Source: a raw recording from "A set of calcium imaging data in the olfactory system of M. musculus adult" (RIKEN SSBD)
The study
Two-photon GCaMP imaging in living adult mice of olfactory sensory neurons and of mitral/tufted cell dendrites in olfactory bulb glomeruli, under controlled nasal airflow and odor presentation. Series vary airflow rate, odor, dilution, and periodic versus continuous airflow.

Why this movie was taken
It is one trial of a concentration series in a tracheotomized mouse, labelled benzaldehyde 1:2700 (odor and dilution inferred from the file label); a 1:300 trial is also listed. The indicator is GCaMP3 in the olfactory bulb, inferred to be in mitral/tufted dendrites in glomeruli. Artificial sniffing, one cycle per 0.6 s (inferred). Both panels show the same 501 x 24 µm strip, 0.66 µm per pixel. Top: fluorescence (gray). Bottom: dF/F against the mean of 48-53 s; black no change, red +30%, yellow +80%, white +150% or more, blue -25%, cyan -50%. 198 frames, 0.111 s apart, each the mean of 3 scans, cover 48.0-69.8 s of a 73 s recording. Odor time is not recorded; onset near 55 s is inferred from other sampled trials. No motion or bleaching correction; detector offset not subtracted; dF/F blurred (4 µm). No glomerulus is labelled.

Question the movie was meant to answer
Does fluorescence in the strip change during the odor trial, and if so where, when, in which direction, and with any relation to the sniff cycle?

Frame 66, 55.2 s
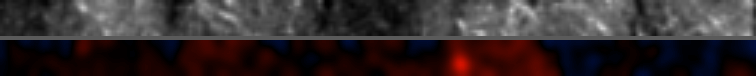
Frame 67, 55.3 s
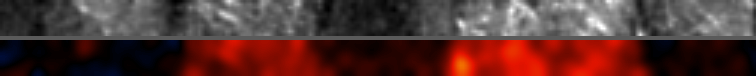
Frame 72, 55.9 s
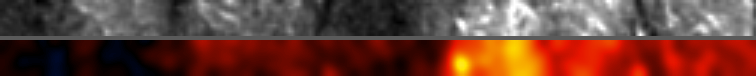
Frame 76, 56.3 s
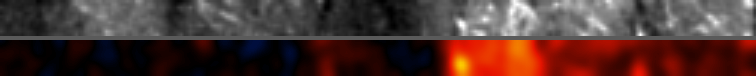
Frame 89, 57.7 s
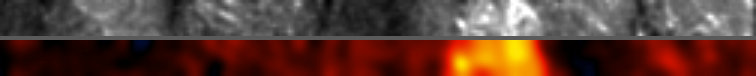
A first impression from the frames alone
The responding set of glomeruli changes between the first and second airflow cycle. In the first cycle (55.3-55.5 s) the tufts across the dim stretch and the neighbour respond strongly, and the tufts past the far gap are flat. One 0.6 s cycle later (55.9-56.0 s) the tufts across are nearly back to baseline, the neighbour is falling, the near glomerulus has become strongest and the tufts past the far gap have joined. By 56.6 s only the near glomerulus is strong. The rank order of the first cycle is therefore not that of the plateau. Known work describes odor latencies and sniff phases that differ between glomeruli. A change of membership from one artificial sniff to the next, within four adjoining groups, is worth testing. Fast inhibition recruited by the first volley, or a concentration overshoot at valve opening, are guesses.

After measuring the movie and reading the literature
Odor-responding glomeruli change rank after first airflow pulse
In one recording of a mouse smelling weak benzaldehyde, two patches of smell-relay dendrites respond mainly to the first pulse of scented air, two keep growing, and one responds clearly only from the second pulse, so the order of the patches changes within about half a second; at a stronger dose the change is slower.

The tests that would settle cause cannot be run here: there is no same-dose repeat, odor sensor, sensory-axon recording or receptor block. The one available comparison, 1:300 in the same field, came out against an abrupt swap at every dose. The claim kept is therefore narrow: in 1 of 2 trials, the order of five groups of tufts changes between the first and second odorised inhalation.

With 1:2700 benzaldehyde the first cycle lights the tufts across the dim stretch (dF/F 0.72), the neighbour (0.93), the near glomerulus (0.57) and a spot on its edge (1.16); the far tufts barely move (0.06). In the second cycle near reaches 1.11 and far 0.38, while across and neighbour fall to 0.36 and 0.57; by the third these two are within their odor-free range. The order also changes in absolute dF and with a local baseline. By strict threshold only 1 of 5 groups joins at cycle 2 and 2 of 5 leave at cycle 3. With indicator decay removed, across gets almost no new drive in cycle 2; the neighbour gets little (0.04-0.34). The column pattern correlates 0.22 with the plateau in cycle 1 and 0.92 in cycle 2.

Could processing have made this? Three-scan averaging and 8-bit display blur about 0.1 s and cannot create opposite trends in adjoining regions; shifts, repeated frames and saturation are negligible. The strip shows only a slice of each glomerulus, and indicator decay lengthens responses.

At 1:300 the first-cycle pattern is nearly the same (r=0.97), and across and neighbour are again early and declining, but they peak in cycle 2 and fade over several cycles; no group changes threshold membership. Far again rises about threefold at cycle 2, though with a small response in cycle 1.

The reader's guesses fail in simple form. Near and spot grow from cycle 1 to 2 in both trials, against a shared overshoot; at 1:300 a larger first volley is followed by more drive, against shut-off by that volley alone. I infer, at about 70%, glomerulus-specific adaptation and facilitation while odor dose still rises. Its site, sensory neuron or bulb, is untested.

The nearest paper opened, PMC8059884, already reports transient, sustained and facilitating glomeruli over artificial inhalations, decorrelating by the second 387-ms bin; PMC8578712 shows a multisynaptic share in the adaptation. Left as new is one example, with transients lasting longer at the higher dose. The source paper could not be opened and may plot these traces.

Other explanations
1. Concentration overshoot at valve opening, about 7%. It should make near and spot largest in cycle 1; they grow in 2 of 2 trials (near 0.57 to 1.11; 1.63 to 2.56), and across and neighbour grow into cycle 2 at 1:300. A shared overshoot is contradicted; a component-specific one is not. No odor sensor.

2. Rising dose with thresholds only, about 8%. It explains near and part of far's delay: far does exceed its odor-free maximum already in cycle 1 at 1:300 but not at 1:2700, which favours this rival. It does not explain the loss of across and neighbour while near holds, and far is not larger at 1:300 (cycle 2, local baseline: 0.30 vs 0.43). Dose-dependent suppression would make across and neighbour weaker at 1:300; they are stronger.

3. Fast inhibition by the first volley as sole cause, about 12%. It fits 1:2700. At 1:300, with a larger first volley, drive rises in cycle 2 (across 1.12 to 1.59, neighbour 1.74 to 2.68 at tau 0.3). Inhibition building over 1-2 s stays possible.

4. Spontaneous coincidence, motion, display or out-of-focus light, about 3%. Spontaneous neighbour events reach 0.2-0.3; the onset events are 0.7-0.9, synchronous, and present at the other dilution. Shifts are negligible. Far/near is 0.11 in cycle 1 and 0.34 in cycle 2, so far is not a scaled copy of near.

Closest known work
Nearest: PMC8059884 (Moran et al. 2021, passages read). Artificial inhalation in mice, glutamate imaging on mitral/tufted tufts with matching jRGECO1a calcium. Under one odor, glomeruli show transient-onset, sustained, facilitating and suppressive patterns over successive inhalations; field patterns decorrelate by the second 387-ms bin (delta r 0.52); concentration changes adaptation and recruits facilitating glomeruli. What is left as new: only this example (odor, strip, cycle-by-cycle order at two dilutions), and transients lasting longer at the higher dose, where that paper reports more adaptation.

PMC8578712 (passages read): same classes at 3 Hz; blocking multisynaptic transmission reduces adaptation across inhalations.

PMC4672005 (passages read): mitral/tufted spiking changes abruptly after the first sniff in awake mice; units, not glomeruli.

PMC6397952 (passages read): some mitral/tufted cells respond to a rise between sniffs, 7 of 28 not at first onset; relevant to far.

PMC12236928 (preprint, passages read): early-activated glomeruli stable across concentration, later inhibition; within-sniff timing.

PMC3610170 (passages read): sniff-triggered averages with per-sniff amplitudes.

PMC6597857 (passages read): single-inhalation dynamics.

Patterson 2013, Díaz-Quesada 2018 and Eiting & Wachowiak 2020 (decorrelation over repeated inhalations) are known only as citations in PMC8059884; searches did not return them.

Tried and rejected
Motion, duplicate frames and saturation as causes. Indicator decay as sole source: it explains most of the cycle-2 remnant in across and part or most of it in the neighbour, not the growth of near or far. Far being one cycle or a large phase late. Irregular sniff clock at onset. Baseline choice and offset: order change persists with a local pre-odor baseline and absolute dF. Shared overshoot and pure threshold, against 1:300. My first wording that far 'skips' cycle 1 and has similar size at both doses was dropped: it is small, not absent, and about 30% smaller at 1:300. The dim stretch was not used (low baseline, pre-odor event at 54.75 s).

